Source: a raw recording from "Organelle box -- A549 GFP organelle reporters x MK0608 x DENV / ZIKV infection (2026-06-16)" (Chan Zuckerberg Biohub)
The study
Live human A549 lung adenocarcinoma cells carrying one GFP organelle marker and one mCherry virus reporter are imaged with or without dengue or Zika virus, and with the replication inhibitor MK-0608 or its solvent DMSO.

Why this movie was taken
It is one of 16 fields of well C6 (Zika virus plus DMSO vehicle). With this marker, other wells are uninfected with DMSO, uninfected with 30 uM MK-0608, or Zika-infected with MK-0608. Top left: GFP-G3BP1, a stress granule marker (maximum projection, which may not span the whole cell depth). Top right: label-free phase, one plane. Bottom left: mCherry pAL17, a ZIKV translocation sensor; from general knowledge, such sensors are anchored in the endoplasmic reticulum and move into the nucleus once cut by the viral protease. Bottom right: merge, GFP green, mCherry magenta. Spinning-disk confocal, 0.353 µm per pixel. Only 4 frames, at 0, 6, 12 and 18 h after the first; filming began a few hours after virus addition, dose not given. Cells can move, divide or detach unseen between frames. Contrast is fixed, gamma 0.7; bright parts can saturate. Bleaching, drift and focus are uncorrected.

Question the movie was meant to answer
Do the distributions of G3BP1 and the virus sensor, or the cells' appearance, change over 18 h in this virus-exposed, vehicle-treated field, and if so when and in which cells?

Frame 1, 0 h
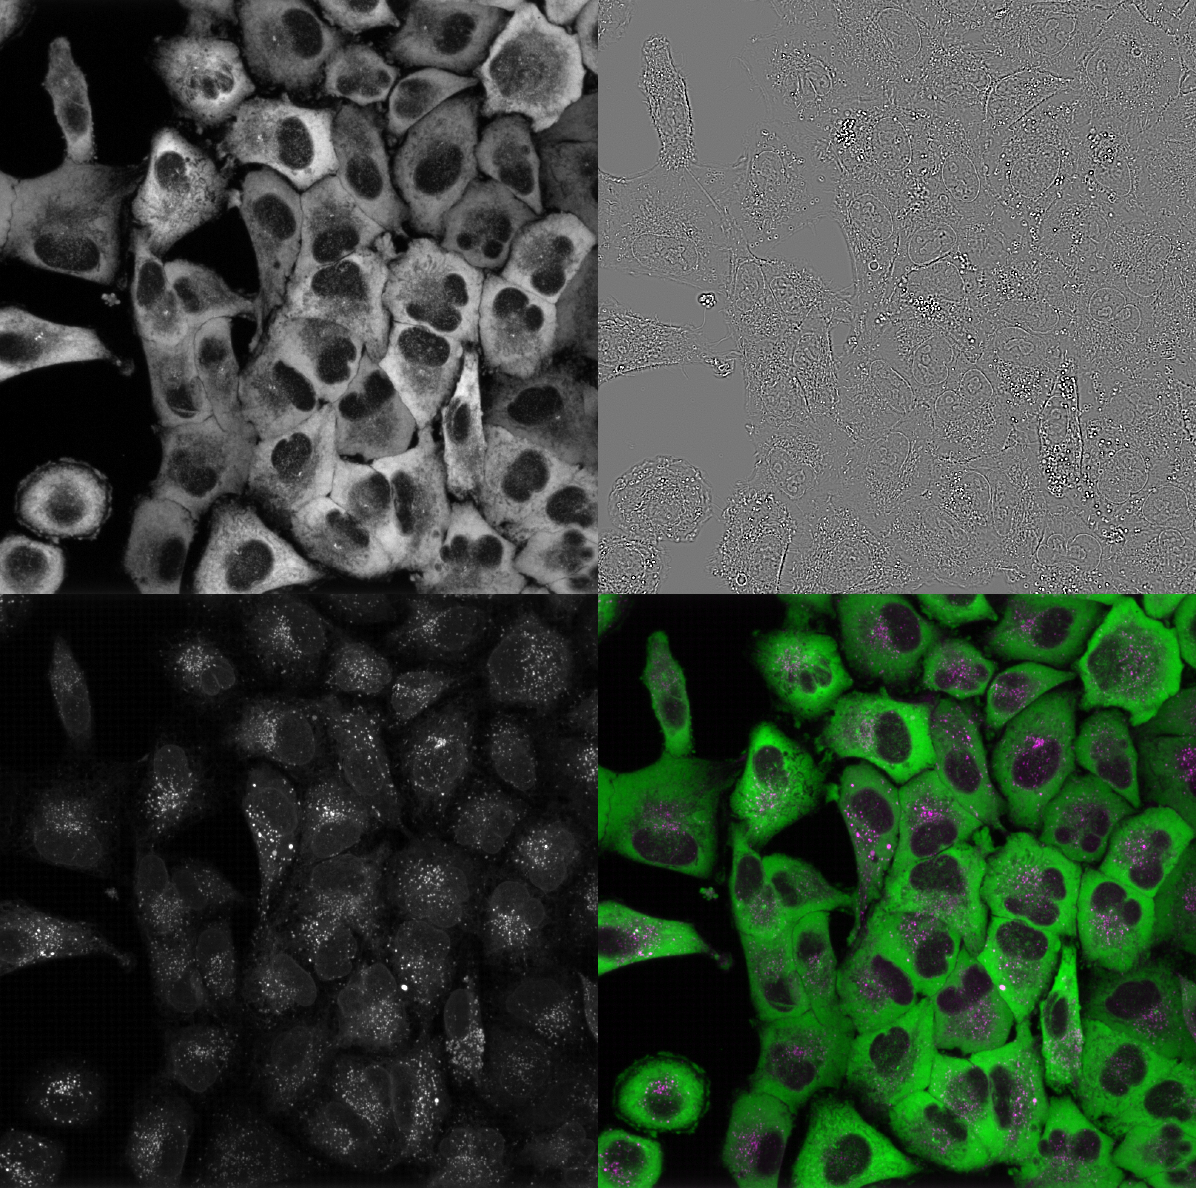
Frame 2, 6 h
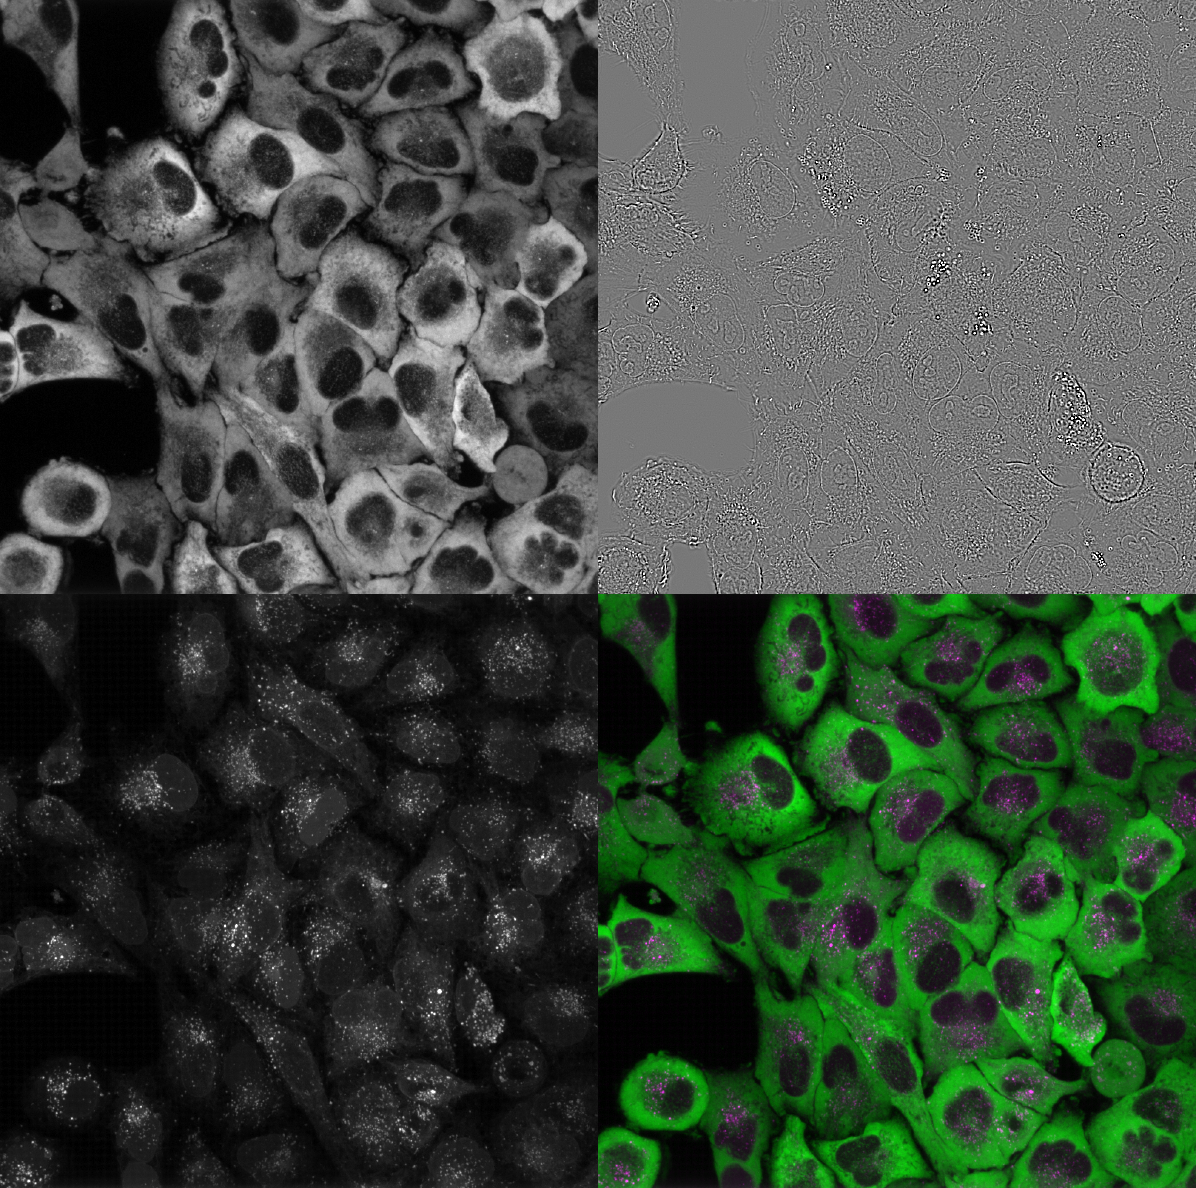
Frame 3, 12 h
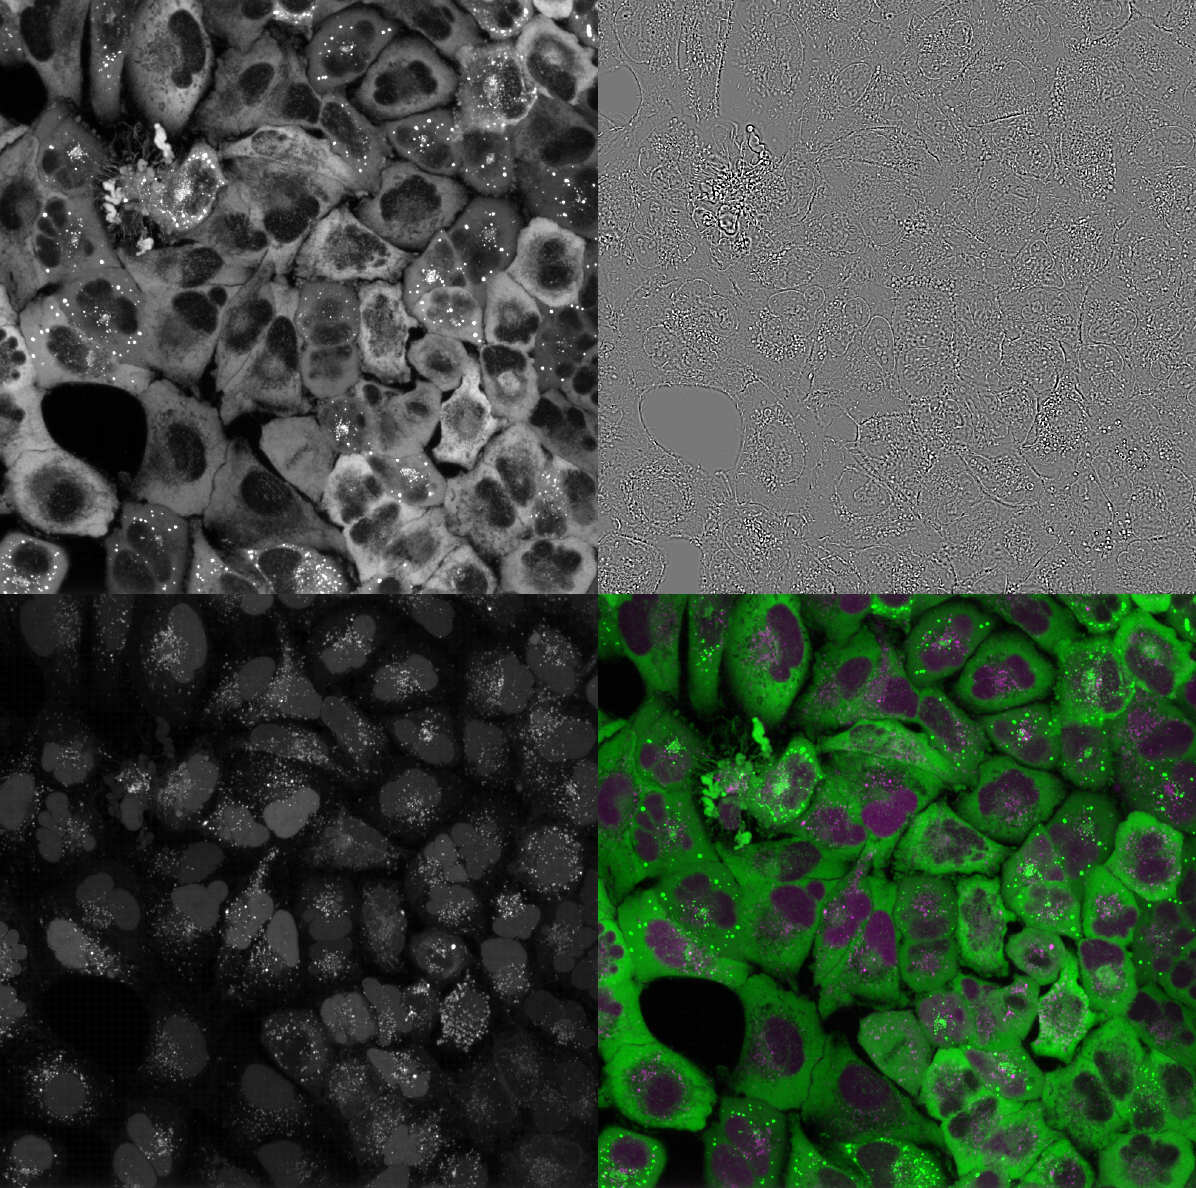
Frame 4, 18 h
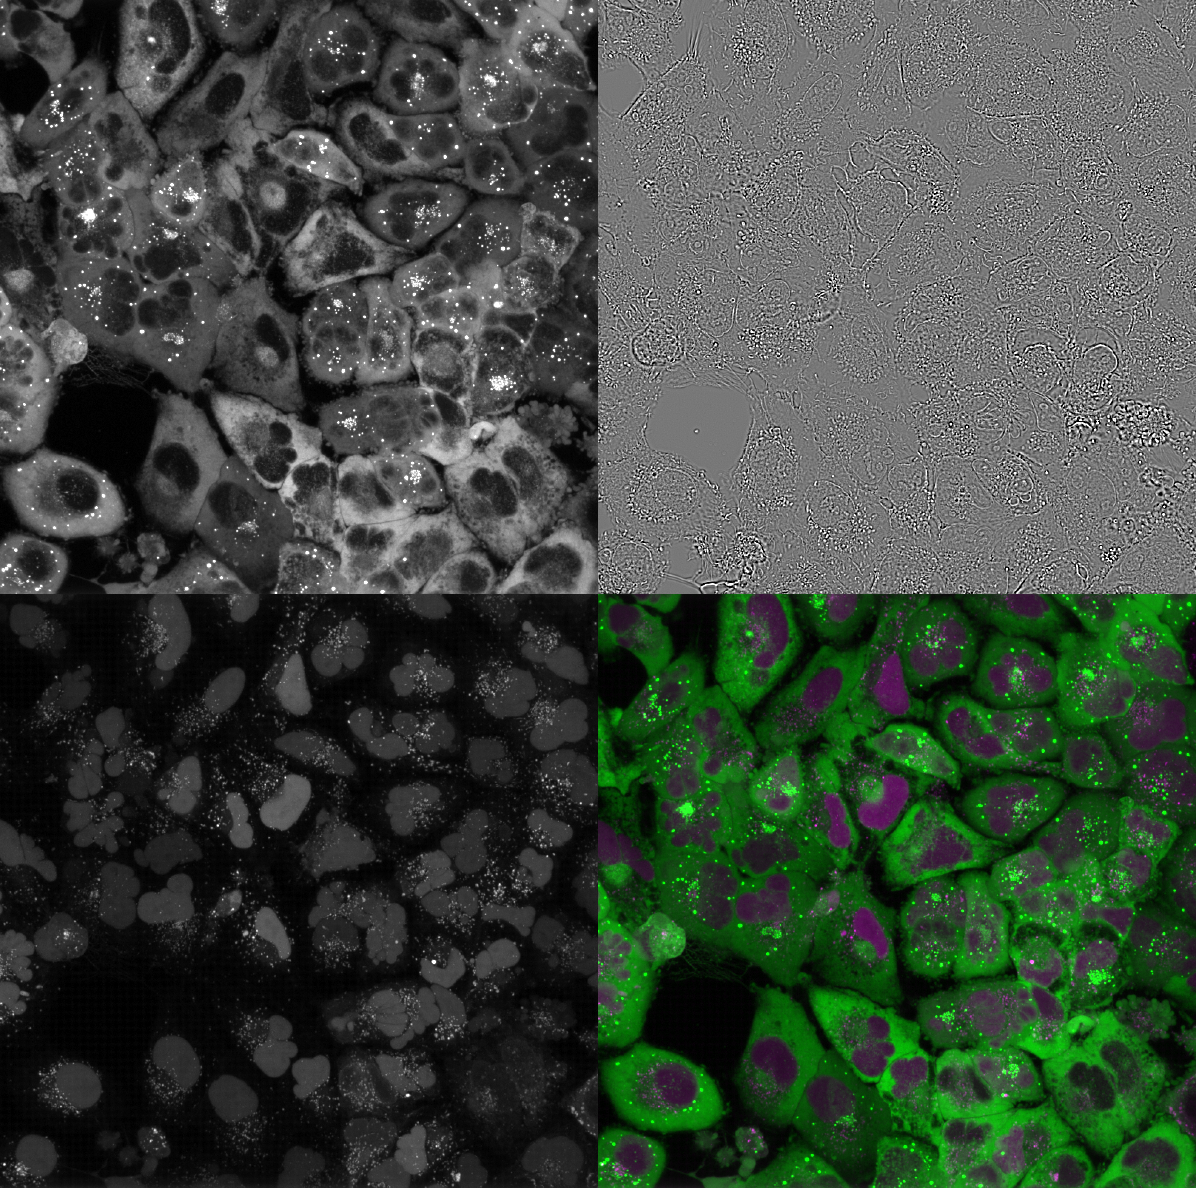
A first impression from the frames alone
A compact round G3BP1 zone sits in the nuclear hollow of sensor-positive cells that lack foci. Frames: at 18 h, a few cells with filled nuclei hold a smooth disc of G3BP1, apparently ring-like in one cell, cupped by a crescent nucleus, with few or no bright foci elsewhere. Similar paler zones appear at 12 h. Known: flavivirus replication membranes gather beside the nucleus and indent it, and Zika RNA can bind G3BP1. Inference: these cells may hold G3BP1 at the replication compartment and so fail to condense it, giving two alternative fates for G3BP1 within one infected sheet. Thick central cytoplasm or a Golgi/centrosome region is the main alternative.

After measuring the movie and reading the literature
Zika-infected cells show a G3BP1 disc beside the nucleus
In three fields of one Zika-infected well, 17 cells (19 of 114 late tiles without strong foci) had a smooth disc or ring of the stress-granule protein G3BP1 beside the nucleus, and at least 5 of 12 followed for six hours then had bright granules at that spot; whether the disc is the virus's copying site was not tested.

Not tested first: nothing in these movies marks Zika's replication compartment, and no inert dye corrects for cell thickness. What the disc is made of is therefore inference.

What is seen is a smooth disc, sometimes a ring, of G3BP1 in the hollow of the nucleus. Clear discs were scored in 19 of 114 late infected tiles, which are 17 different cells, in all three untreated infected fields. None was scored in 45 infected tiles at 6 h, 85 uninfected tiles or 40 tiles from Zika plus MK-0608. The sensor had entered the nucleus in 17 of the 19 tiles.

Several results limit this. Scoring was only partly blind. Doubtful tiles weaken the contrast to 21/114 against 7/125. Three automatic detectors failed to separate conditions. Infected fields come from one well. Re-measured discs were brighter than their ring by a median of 1.39 against 1.22 in controls, but they had been chosen by eye.

The display could contribute. The images are maximum projections, reduced in size and gamma-adjusted. Gamma cannot make a disc, and the disc checked is not saturated. A projection can, however, favour thick central cytoplasm, and the filter used on scoring tiles makes small blobs look blockier, although the main discs are plain in unfiltered images. Thickness alone should also affect controls, which had no clear disc. Crowding by remodelled membranes remains open: the mCherry comparison worked in 6 of 19 discs and was inconclusive (p=0.31).

The first reader suggested that disc and foci are two alternative fates. At least 5 of 12 discs at 12 h were followed by foci at the same site at 18 h, so discs do not generally prevent foci. Nor are they shown to lead to them: 12 of 18 focus-gaining tiles had no scored disc, and at matched sensor level discs gained foci no more often (6/12 against 9/20). Focus-bearing sites show no smooth disc beneath, so the two may exclude each other at a given moment.

The best reading is G3BP1 gathered at the replication compartment (location 0.7, true enrichment 0.55). Zika compartments are toroidal and sit beside the nucleus, and G3BP1 co-localises with Zika dsRNA in fixed Huh7 cells, the nearest known result (PMC6613768). Against it, G3BP1 was not enriched in replication organelles of RNase L-knockout A549 cells (PMC10830107). What is left as new is modest: the live order, disc then foci, in at least 5 of 12 cells of one well. Frames every 10-15 minutes, an inert cytosolic protein and dsRNA or NS3 staining of the same cells would decide it.

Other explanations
1. Two lasting alternative fates (first reader), 0.1: for, cells at main (276,196) and (265,357) were focus-free at 18 h, and with foci masked, focus-bearing sites show no disc beneath (core against bright ring 0.95 v 0.99 in disc-free tiles, n=116 and 93, p=0.03), so disc and foci may exclude each other at one moment. Against, 6 of 12 disc tiles by count (5 clear by eye) gained foci within 20 px; the sixth, main (512,318), may be neighbours moving in.
2. Disc is the obligatory forerunner of foci, 0.15: against, 12 of the 18 focus-gaining 12 h tiles had no scored disc; 6/12 v 12/51, p=0.08; sensor-matched 6/12 v 9/20, p=1.0; at a 30 px radius 6/12 v 20/51, p=0.53.
3. Thick or organelle-poor central cytoplasm, 0.35: for, maximum projection and no inert dye; against, no clear disc in 125 control tiles, and a dark halo around several discs.
4. Golgi/centrosome haze present in all cells, 0.07 as the sole cause: controls have a haze or speck there and supply the 7 doubtful tiles; the clear disc is not seen in them.
5. Cell death: other4 (452,467) blebs by 18 h (1 of 17 cells clearly); 0.05 as general cause.
6. Bleed-through or saturation, 0.02: red puncta are scattered, sensor-bright nuclei are dark in GFP, and the checked disc is not saturated.

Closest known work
Nearest: PMC6613768 (opened in part): fixed Huh7 cells one day after Zika infection; G3BP1 goes from diffuse to strongly co-localised with dsRNA and co-purifies with replication complexes. Same relocation; differs in cell type and in being fixed. Left as new: a live view in A549 cells in which at least 5 of 12 cells with discs later had foci at the same site. 
PMC10830107 (opened): A549 RNase L-knockout, Zika, 24 h; 10% of infected cells with stress granules; G3BP1 not enriched in replication organelles. Contradicts the reading, in a knockout line and fixed cells. 
PMC5531678 (opened by keywords): TIAR at perinuclear Zika RNA sites in Vero; cites JEV capsid-Caprin-1 sequestering G3BP1 near the nucleus, and oscillating granules in hepatitis C. 
PMC13517270 (opened by keywords): toroidal Zika compartment around the centrosome; no G3BP1 passage returned. 
PMC10754076 (opened by keywords): live ER gathering into perinuclear Zika compartments; no G3BP1 passage returned. 
PMC7008361 (not opened, search result only): RNase L-dependent bodies, a possible identity of the foci.

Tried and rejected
Disc-to-ring, octant-isolation and puncta-anchored detectors picked corners between nuclei and control haze and did not separate conditions. Disc as predictor of foci: negative. Diffuse mCherry as volume control: inconclusive, 6 of 19 discs usable. Smooth disc beneath foci after masking: not found, and slightly lower than in disc-free cells; masking removes much of the site, so it cannot tell replacement by foci from never having had a disc. Not possible: stains, inert dye, replicate wells, frames between 12 and 18 h.

